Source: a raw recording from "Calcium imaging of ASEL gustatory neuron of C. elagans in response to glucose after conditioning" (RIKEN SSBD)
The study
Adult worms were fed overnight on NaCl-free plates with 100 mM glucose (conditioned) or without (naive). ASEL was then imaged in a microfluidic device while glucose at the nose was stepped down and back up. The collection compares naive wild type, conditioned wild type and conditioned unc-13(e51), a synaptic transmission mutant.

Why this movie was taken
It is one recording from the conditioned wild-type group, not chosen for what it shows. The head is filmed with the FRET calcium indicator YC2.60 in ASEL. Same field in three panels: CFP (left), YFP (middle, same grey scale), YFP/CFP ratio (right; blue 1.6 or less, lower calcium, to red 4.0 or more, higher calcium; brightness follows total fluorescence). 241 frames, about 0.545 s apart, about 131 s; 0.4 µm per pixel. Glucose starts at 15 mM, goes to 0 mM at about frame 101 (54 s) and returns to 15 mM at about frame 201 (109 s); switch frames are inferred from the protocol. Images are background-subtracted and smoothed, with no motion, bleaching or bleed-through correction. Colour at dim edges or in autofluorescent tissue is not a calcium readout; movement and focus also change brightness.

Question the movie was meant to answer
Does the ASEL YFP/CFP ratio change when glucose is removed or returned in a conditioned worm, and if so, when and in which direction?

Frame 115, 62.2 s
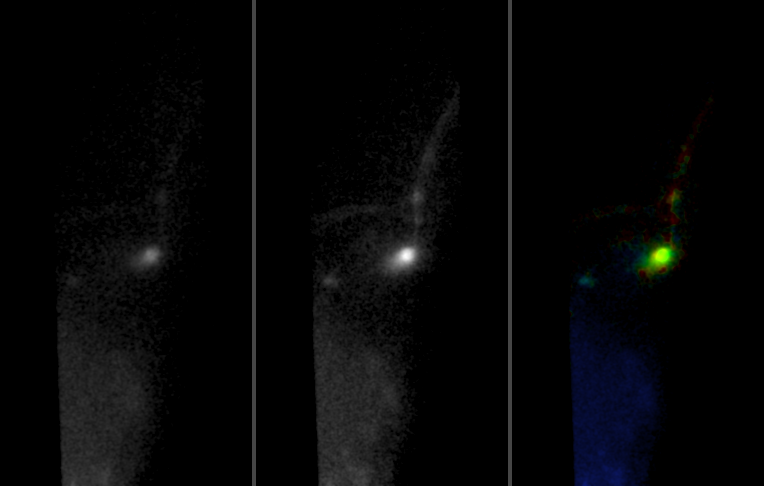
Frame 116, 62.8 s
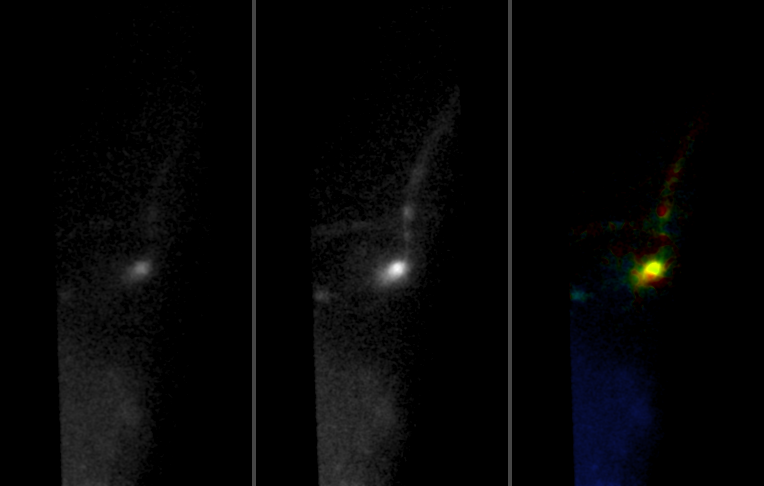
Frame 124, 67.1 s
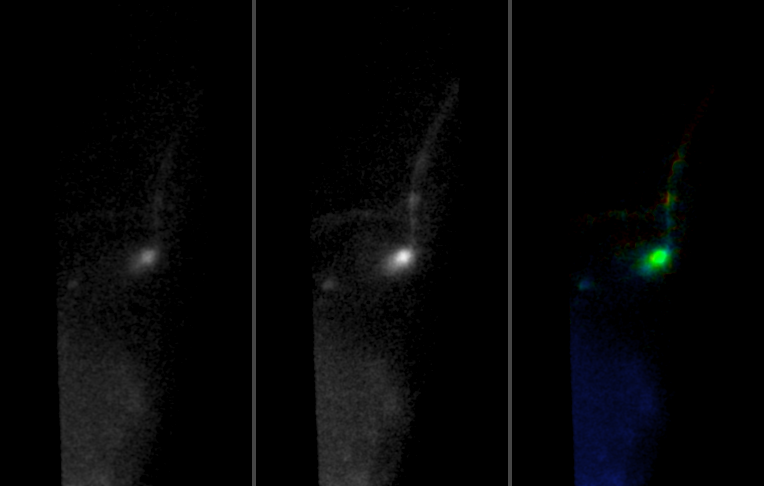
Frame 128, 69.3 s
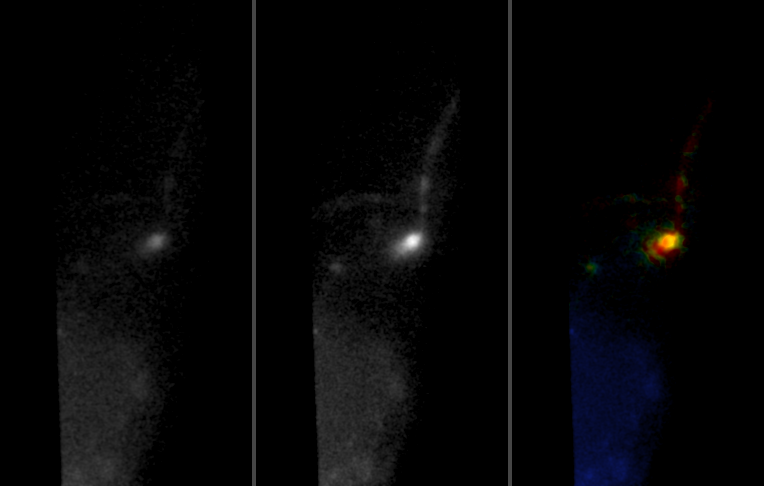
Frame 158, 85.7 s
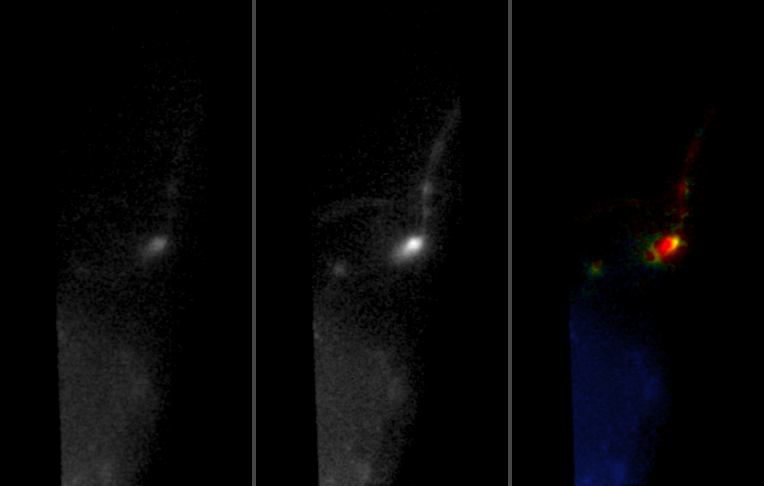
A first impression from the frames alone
ASEL calcium is high while glucose is absent and low while it is present, the opposite sign to its NaCl ON response. Seen: the soma ratio jumps from about 2.6 (54.6 s) to 3.2 (55.1 s). It is mostly 3.4 to 3.95 from 69 s to 109 s, then falls to 2.1 by 115.7 s. CFP and YFP move in opposite directions, and autofluorescent tissue stays low. Both transitions lie within about a second of the inferred switches. Established: ASEL depolarizes when NaCl rises. Inference: glucose may suppress a tonic drive in ASEL, or its loss may recruit an OFF pathway not used for NaCl. Osmolarity or flow at the switch could also contribute. My notes record a similar jump in naive worms and one unc-13 worm, so conditioning and normal UNC-13-dependent release may not be needed.

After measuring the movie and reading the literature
Worm taste neuron switches on when glucose disappears
In five of six films, a worm taste neuron known for responding when salt rises became active within about two seconds of the expected removal of glucose, as the scientists who made the films have already published; what in the solution change triggers it, and how, was not tested here.

Limits first. No movie here tests a mock switch, another sugar, glycerol or NaCl, and the switch times are inferred. So the film can show a calcium change locked to the expected exchange, but not that glucose is the cause, nor how. The contrast with NaCl comes from the literature.

What is seen: in this conditioned worm the ASEL ratio was about 2.6 before the first switch, reached 3.38 two frames after frame 101, averaged 3.68 during frames 130-200, and fell from 3.66 at frame 201 to 2.02 at frame 216. CFP and YFP moved oppositely, the dendrite followed and autofluorescent tissue did not rise with it. Background subtraction, smoothing and panel alignment could distort a ratio in dim pixels, but the result is the same for small and large soma regions and no soma pixel was clipped to zero CFP. The excerpt is the whole recording, so selection of frames does not produce it.

What counts against a simple reading: the high state lapsed to 2.67 at frame 123 in 0 mM, and the recovery was a larger step than the one at the switch. In that period the ratio followed soma position (x 0.80, y -0.69), so movement or behavioural state may contribute. The fall took six to eight seconds.

Across movies, the rise at removal appears in 5 of 6, including both naive worms, both conditioned ones and one of two unc-13 worms. In each it exceeds every pre-switch step. A distinct fall at return appears in only 3 of 6: the naive4 and unc13_2 falls are no larger than their other falls, and unc13_5 shows neither transition. So the "low when present" half is weaker than the "rise when absent" half, and independence from UNC-13 rests on one worm here.

The source paper already reports all of it. PMC10503759 states in its abstract that ASEL activity rises when glucose decreases. Its Results contrast this with ion ON responses, describe high calcium during low glucose and a rapid drop on return, and report the same response in unc-13 in groups of 14, 13 and 12 worms. Fig 2C and 2D captions match this protocol; the figures were not viewable. Methods adjust osmolarity with glycerol, which weakens an osmotic account but leaves a glycerol increase untested.

The nearest other paper opened, PMC6401061, shows all-or-none depolarisation of ASEL to NaCl. Repeated abrupt re-rises in two of six movies could be related, but one coincides with movement, so this is only a lead. As a finding, this confirms a published headline result.

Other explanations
1. Movement, focus, bleaching, or image processing: about 3% for the two switch responses. Against: reciprocal CFP/YFP, reversal, unchanged by ROI size, no zero-clipped soma pixels, flat autofluorescence in the same frames, soma moving 1-2 px/frame at the main-movie rise. For: ratio tracks soma position within the low-glucose period of the main movie (x 0.80, y -0.69); naive4 moves 3-6 px/frame at its rise; unc13_2 shifts about 100 px at frames 107-112, but its rise precedes that (frames 102-106). Movement stays a live account of the main movie's dip at 112-124.
2. Flow or pressure at the valve switch: about 7%. Against: opposite signs at the two switches where both respond; the paper says ASER did not respond. For: no mock switch in this set; naive4 rises (2.25 to 2.51) at the return switch before falling.
3. Osmolarity or glycerol: about 10%. Methods say osmolarity was adjusted to 350 mOsm with glycerol, making an osmotic step unlikely; but if the 0 mM buffer was compensated, glycerol rises as glucose falls, and an ON response to it would look the same (inference, untested).
4. Spontaneous fluctuation: unlikely to place the rise at the switch in 5 of 6 movies, but sufficient for unc13_5 and possible for events within 0 mM.
5. Drive from another neuron: argued against by unc13_2 only, not by unc13_5; peptides remain open, as the authors say.

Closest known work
PMC10503759 (opened, passages): the source paper; same neuron, sensor, step, groups and conclusion, including the contrast with ion ON responses and the unc-13 result. It reports averages, not this one worm. Left as new: only the single-worm interruptions within 0 mM, unproven.
PMC6401061 (opened, passages): NaCl up-steps evoke all-or-none, EGL-19-dependent depolarisation in ASEL, sustained during application; cites ASE responses in unc-13 and unc-31. Same cell and abruptness; different stimulus and opposite sign. Its bath contained 10 mM glucose throughout, so glucose removal was not tested.
PMC6333676 (not opened; abstract): ASEL/ASER signalling to AIB after NaCl changes.
PMC8429449 (not opened; abstract): ASE calcium plasticity to NaCl.

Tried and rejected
Local-background subtraction, saturation and duplicate-frame checks and ROI size and zero-clipping checks in all six movies did not remove the response. Autofluorescence drawn relative to the soma was flat through the rise in all six (change at most 0.07); an earlier fixed strip in unc13_2 gave 1.49 because the worm shifted, and is discarded. A claim that conditioned worms hold higher is not made from 2 versus 2 worms. Cannot be run here: mock switch, sorbitol or glycerol step, NaCl step, dye timing, tax-4, che-1 or unc-31. Searches for an earlier ASEL glucose OFF response gave only the source paper.

